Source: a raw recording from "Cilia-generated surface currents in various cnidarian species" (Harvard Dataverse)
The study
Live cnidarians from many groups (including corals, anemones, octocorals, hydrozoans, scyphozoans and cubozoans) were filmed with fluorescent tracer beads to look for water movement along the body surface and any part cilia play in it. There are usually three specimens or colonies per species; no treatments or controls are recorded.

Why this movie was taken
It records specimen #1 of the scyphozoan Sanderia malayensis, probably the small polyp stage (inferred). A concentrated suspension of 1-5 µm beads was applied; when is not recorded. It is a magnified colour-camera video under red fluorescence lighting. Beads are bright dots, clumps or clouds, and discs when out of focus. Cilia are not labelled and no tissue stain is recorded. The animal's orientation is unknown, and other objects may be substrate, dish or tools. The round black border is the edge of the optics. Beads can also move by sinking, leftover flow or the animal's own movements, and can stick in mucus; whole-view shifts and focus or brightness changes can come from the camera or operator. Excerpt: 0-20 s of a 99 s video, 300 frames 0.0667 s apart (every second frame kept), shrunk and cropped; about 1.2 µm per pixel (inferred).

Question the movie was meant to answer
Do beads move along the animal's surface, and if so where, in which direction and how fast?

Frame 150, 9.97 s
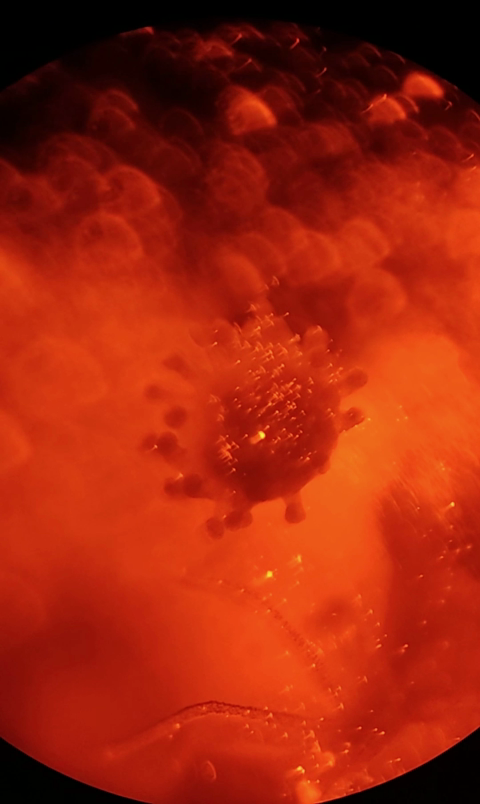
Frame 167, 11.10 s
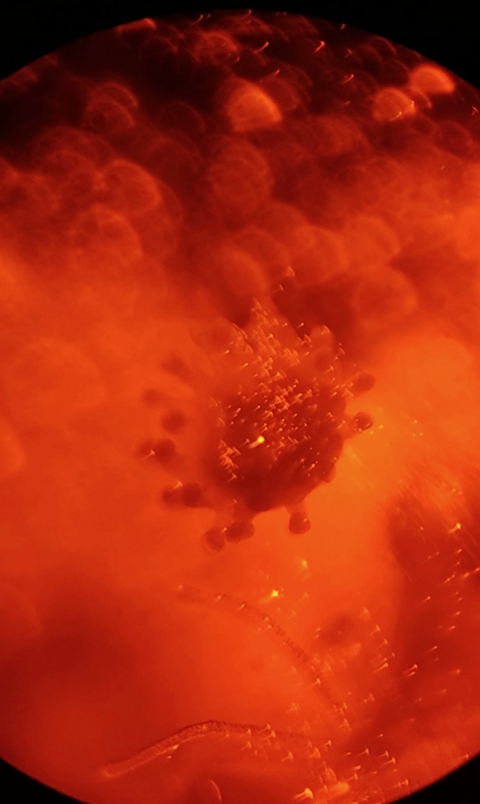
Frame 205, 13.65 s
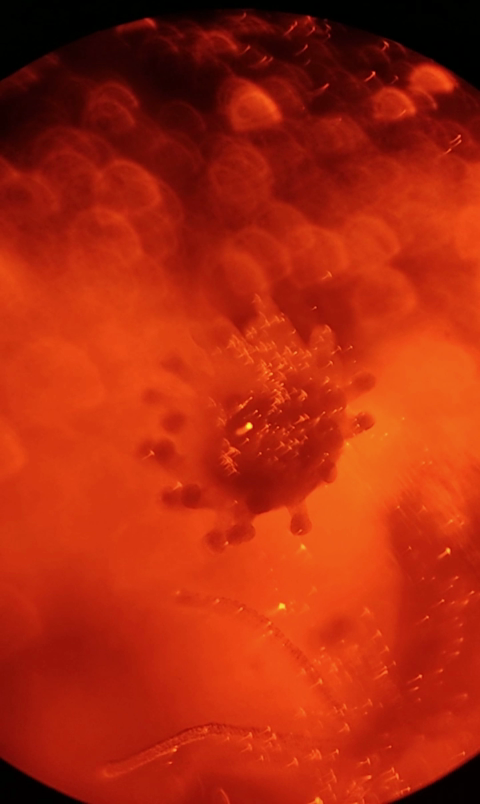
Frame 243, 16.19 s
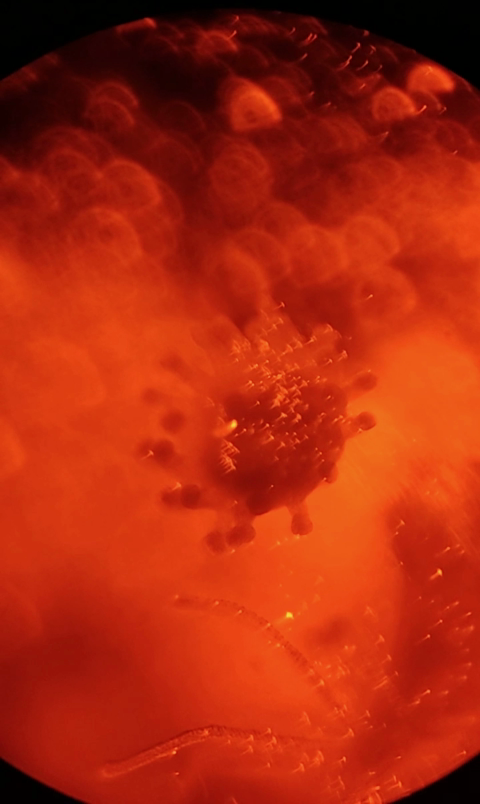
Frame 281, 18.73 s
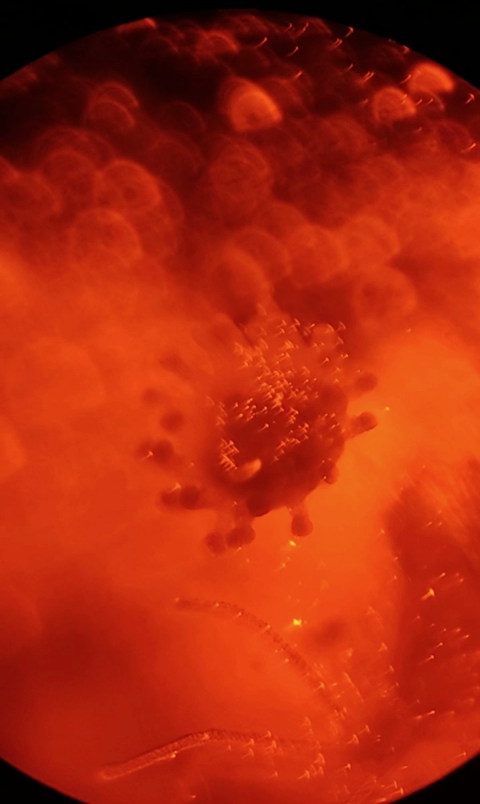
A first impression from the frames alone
A long-held clump leaves about three times faster than the beads streaming around it. Seen: the clump stays with the tissue for about 13 s, moves about 20 µm in 0.4 s (about 45 µm/s, notes), then slows to about 20 µm/s and near 8 µm/s at a turn. Neighbouring small beads move at about 15 µm/s, and the bead row beside it does not move. Simple release into the same stream should bring the clump to stream speed without overshooting it. Inference: a stretched mucus tether may have snapped and recoiled, a local ciliary or tissue action may have ejected it, or it may have risen briefly into a faster layer. If it was ejected, the surface may shed particles individually.

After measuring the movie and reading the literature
Bead clump breaks away through an uneven stream
One bright clump of beads that had lingered on a jellyfish polyp broke away at about 50 micrometres per second for less than half a second, and 4 of 35 free beads moving nearby reached similar speeds, so ordinary uneven flow can explain it, though depth was not measured.

The decisive tests, depth and labelled mucus, cannot be run on this movie: it is one projected view with every second frame dropped. What follows concerns one clump in one of three movies.

On this Sanderia malayensis polyp small beads move leftward over the disc, turn near the left side and return down-right. A bright clump lingers among them for about 13 s, though it creeps at a few micrometres per second. It then swings, nearly pauses, and leaps. Over 0.4 s it averages 43-49 um/s, as the first reader noted; two single steps reach 86-93 um/s. It slows at the turn and continues down the return limb. The rim does not move at release, and there are no repeated frames.

The comparison with neighbours must be narrowed. Typical straight-moving beads make 18.5 um/s, but their 99th percentile is 47 um/s. In a nearby box, 4 of 35 moving tracks exceed 45 um/s over 0.4 s; one coincides with the leap, though it heads mainly leftward. One small bead beside the clump had taken the clump's path at 49 um/s two seconds earlier. Entry into a fast part of an uneven flow therefore explains the event adequately, at about 60%; that cilia drive the flow is inferred.

Several measurements go against this reading. Close to the leap path in frames 185-215, none of 6 tracks moved along the leap faster than 14.7 um/s, and most ran the other way. Over two frames the clump made about 88 um/s, more than the 73.7 um/s maximum for free beads near the path. The small bead may have been another release rather than a tracer of free flow. Projection can place beads of different depths side by side, so it could create the apparent overshoot, and equally the apparent match. Dropped frames, compression and centroid noise may exaggerate the single steps.

A mucus tether remains possible, at about 22%. The clump kept a nearly constant distance from one fixed bead while swinging, but 2 of 8 reference beads fit that test; a faint streak at the old site brightens gradually and mixes with halo. Local ejection is untested, since the clump hides the tissue beneath it.

The nearest paper, the source study PMC13111671, reports currents in this species and beads adhering to its surface; the passages read do not describe this event. Mucus recoil is known in pig airways, ciliary vortices in corals. Candidates in the two other movies were not inspected. What is new is a single ambiguous event, of low interest.

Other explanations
1) Breakage or recoil of a mucus strand, about 22%. For: in frames 197-203 the clump stays 13.5-14.5 px from a fixed bead near (426,266) while swinging, then moves away; beads and a faint streak are visible at the old site from frame 204; local tracked beads mostly move the other way; the two-frame speed is above near-path beads. Against: 1 other of the 8 reference beads gives an equally constant distance; comet-like optical tails lie along the supposed bridge; the streak brightens gradually (104 to 120 grey levels, frames 199-206) and is mixed with clump halo; the leap is neither toward nor straight away from the supposed anchor. Needed: labelled mucus. Not testable here. 
2) Local ejection by cilia or tissue, about 5%. Against: the rim does not move at release. Displacement of tissue directly under the clump, the test the first reader named, could not be measured because the clump covers it. 
3) Nematocyst discharge, under 2%: no direct evidence. 
4) Artefact inflating the speed, about 5%: single-step centroid noise during the hold is 7 um/s median, up to 21, and dropped frames or compression may cause pause-and-jump steps. The leap itself is visible in frames. 
The remainder is undecided.

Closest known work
PMC13111671 (opened in passages) is nearest: same dataset and species, surface currents and bead tracks. Left over: one clump's pause and fast departure, which the passages read do not describe. 
PMC9060506 (opened in passages): microdisks on elastic mucus strands recoil abruptly in cystic fibrosis pig airways; same idea as the tether rival, different tissue and scale (frames of about 8.5 s), with a chemical test that is missing here. 
PMC7200650 (opened in passages): cilia-made vortices at a coral surface; same kind of recirculation, different animal. 
PMC13319206 (opened in passages): particle acceleration near ciliated black coral surfaces, averages 271-341 um/s; different animal, faster. 
PMC9473484 (opened in passages): sponges shed mucus clumps by contraction; different and slower mechanism.

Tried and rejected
Camera or gross tissue jump: rejected by rim registration. Repeated frames: none. Constant-radius swing as proof of a tether: not specific, 2 of 8 reference beads fit. Streak at frame 204 as a suddenly appearing thread: the diffuse rise is gradual, and the one-frame change at its centre is -0.9 against a null 95th percentile of 14.7. A line profile along the supposed strand gave no clear step. The first hold-then-jump count in the main movie (92) included many at the camera shift; it was replaced by a stricter count that leaves the shift out. The 49 um/s bead's track before frame 173 may be another bead; only frames 174-182 are relied on.

